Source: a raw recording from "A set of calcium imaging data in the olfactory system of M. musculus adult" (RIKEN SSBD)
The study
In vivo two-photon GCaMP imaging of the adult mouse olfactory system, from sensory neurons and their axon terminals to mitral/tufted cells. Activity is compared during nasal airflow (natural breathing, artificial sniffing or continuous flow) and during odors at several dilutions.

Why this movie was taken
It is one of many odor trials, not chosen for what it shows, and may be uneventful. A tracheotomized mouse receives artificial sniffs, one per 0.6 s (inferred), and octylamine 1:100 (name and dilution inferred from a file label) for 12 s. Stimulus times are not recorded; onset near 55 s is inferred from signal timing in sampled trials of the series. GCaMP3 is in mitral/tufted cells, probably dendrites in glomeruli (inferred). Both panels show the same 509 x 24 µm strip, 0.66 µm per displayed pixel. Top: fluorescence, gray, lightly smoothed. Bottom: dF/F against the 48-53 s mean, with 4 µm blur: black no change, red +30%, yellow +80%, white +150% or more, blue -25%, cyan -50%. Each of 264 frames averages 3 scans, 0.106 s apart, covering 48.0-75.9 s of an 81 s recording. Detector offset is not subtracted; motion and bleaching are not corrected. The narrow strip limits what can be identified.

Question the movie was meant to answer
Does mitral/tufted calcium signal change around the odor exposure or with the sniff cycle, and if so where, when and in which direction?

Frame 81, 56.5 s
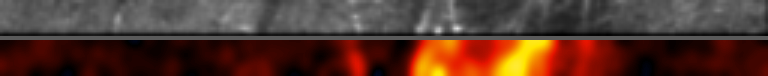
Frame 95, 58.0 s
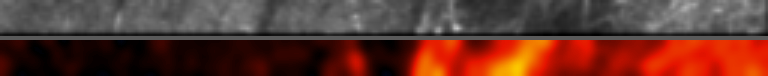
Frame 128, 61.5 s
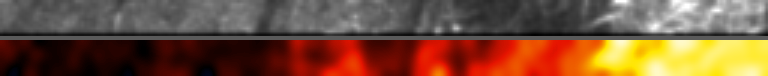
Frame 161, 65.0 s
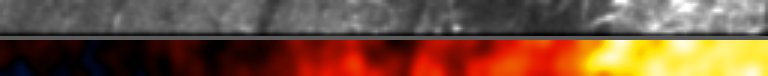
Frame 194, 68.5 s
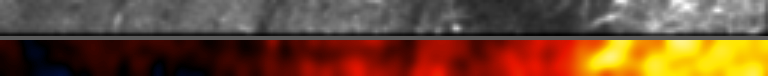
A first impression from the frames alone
Last on, last off: the far-right zone shows hysteresis that a simple odor-threshold account does not predict. Seen: far-right dendrites join about 1.5 s after the first group. They fall later in the shared decline near 67 s and stay about 50% above baseline at the end. Established: if late onset only meant a high threshold while odor builds up, the same cells should drop out first as odor falls. Inference: three other accounts fit. A sticky amine could reach and leave that epithelial region late (sorption along the airway). The glomerulus could hold a self-sustaining state through recurrent excitation. Or inhibition could gate it at first and then release it. Sensor saturation could delay the visible fall but not the late onset. The notes treat the late onset and the slow offset separately; together they constrain the mechanism.

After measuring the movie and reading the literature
Slow smell glomerulus: late on, last off unclear
In four repeats of a 12-second octylamine odor, one patch of the mouse smell center switches on seconds after its neighbours and fades slowly, but whether it is really the last to fade depends on which neighbour it is compared with and how the signals are scaled.

Not testable here: odor concentration at the nose, sensory input, inhibition, another odor or dilution, and the true end of the response, since the excerpt stops while the far right is half up. Everything below is four trials of one field in one mouse.

Seen in 4 of 4: an early group lights near 55.1-55.5 s and peaks before 57.5 s; the far-right glomerulus reaches half-height only at 59.3-61.4 s and still stands at about +50% near 75 s. Motion and clipping are small.

The claim 'last on, last off' is only half safe. Far right starts its fall later than the first group in 2 of 4 trials. As a share of its late plateau it keeps less than the first group in 4 of 4. As a share of peak it keeps more, or ties, in 4 of 4, and it outlasts an early thin column in 4 of 4. These last two favour the first reader. The mid zone, the latest to half-rise, falls fastest in 4 of 4, as thresholds predict.

The reason the scalings disagree is that the early group is not a steady readout of odor. Its contrast over adjacent tissue shrinks to about zero by 64-66 s and returns to 0.06-0.10 by 75 s in 4 of 4. This gives most of the loop. Against the mid zone the loop is small. The subtraction may overcorrect, so the size of this dip is uncertain.

Does this defeat a threshold account? For the far right, no: one slow drive with fixed sigmoids fits far right at R2 0.99. For the whole strip, yes: low-threshold zones should outlast high-threshold ones and the early column does not. A low-threshold response that adapts or is suppressed at higher drive has to be added. Slippage of far-right half-rise over trials and continued sniff modulation in the mid zone favour slow odor clearance. A regional delay model fits nearly as well (0.98-0.99), though with no delay at offset, so regional sorption remains open. A small dip in the far right precedes its rise in 1 of 4 trials, a weak hint of inhibition.

Known: slow, persistent and adapting glomeruli side by side (PMC8059884; PMC6397951) and rise-then-fall dose responses (PMC11908152). New is at most this octylamine example. Cause is inferred throughout.

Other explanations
Regional sorption (late arrival, late clearance), about 17%. For: delay-and-filter fit R2 0.980-0.990 with on-delay 2-4 s in 4 of 4; edge process x 590-625 lags on and off in 4 of 4. Against: best off-delay in that fit is 0 s in 4 of 4; mid zone is later on but goes off sooner.
Inhibition then release of the far right, about 10%. For: in trial 20 the far right dips to -0.023 at 55.5 s against smoothed baseline sd 0.010, just past its lowest baseline value. Against: no dip below baseline minimum in the other 3 of 4. Inhibition that only cancels excitation is untested.
Self-sustained recurrent state, about 4%. For: long tail. Against: decline starts without delay. Continued sniff modulation (0.031-0.052) is weak evidence, as the far right had 0.020-0.024 before odor.
Slow calcium clearance or sensor saturation, about 8% as cause of the tail. For: plateau 62-66 s. Against: does not give late onset.
Motion, clipping or display, under 1%.

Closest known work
Nearest: PMC8059884 (opened). Glutamate onto mitral/tufted dendrites is transient, slowly facilitating or slowly returning; higher concentration adapts sensitive glomeruli and recruits slowly rising weak ones; build-up of odorant at the epithelium is named as a possible cause. Differs: other odors, shorter exposure, no on/off trajectory.
PMC6397951 (opened): slow-rising glomeruli peaking long after a 2 s odor beside persistent and fast ones. Differs: aldehydes, other cells.
PMC11908152 (opened, a check, preprint): mitral/tufted glomeruli whose response rises then falls with concentration, linked to sensitivity and modelled with interglomerular inhibition. Fits the first group. Differs: steady concentrations, awake; they state their decrease is not rapid adaptation.
PMC6768483 (opened): some lateral glomeruli active after odor delivery, sensory axons. PMC4672005 (opened): adaptation resembles lower concentration. PMC8127944 (opened): plume tracking, on/off periods excluded.
Left as new: only the octylamine example with on and off legs in one field, and the edge-process lag.

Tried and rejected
Absolute sniff phase: at 1.645 Hz it seemed to show a locked odor phase; at 1.667 and 1.68 Hz it changed, so it was dropped. Far-minus-first phase differs after odor in 4 of 4 (+1.1 to +2.5 rad at 71.5-75.7 s, -0.2 to +0.4 before), which goes against a simple return to baseline in both, but first-group modulation is then 0.004-0.009 with error 0.003. My first version called 'last off' refuted; the own-peak and early-column measures do not allow that. My statement that no far-right dip exists was wrong for trial 20. Averaging: 0.3 s frames, 4 um blur and box means cannot make a 4 s delay or an 8 s tail, but blur and scattered light can feed far-right signal into the early group's plateau; gap and side subtraction may over-subtract in turn. Detector offset scales amplitudes, not shares. The excerpt ends at 75.9 s, before any zone but the early column nears zero, so true off order is not seen.

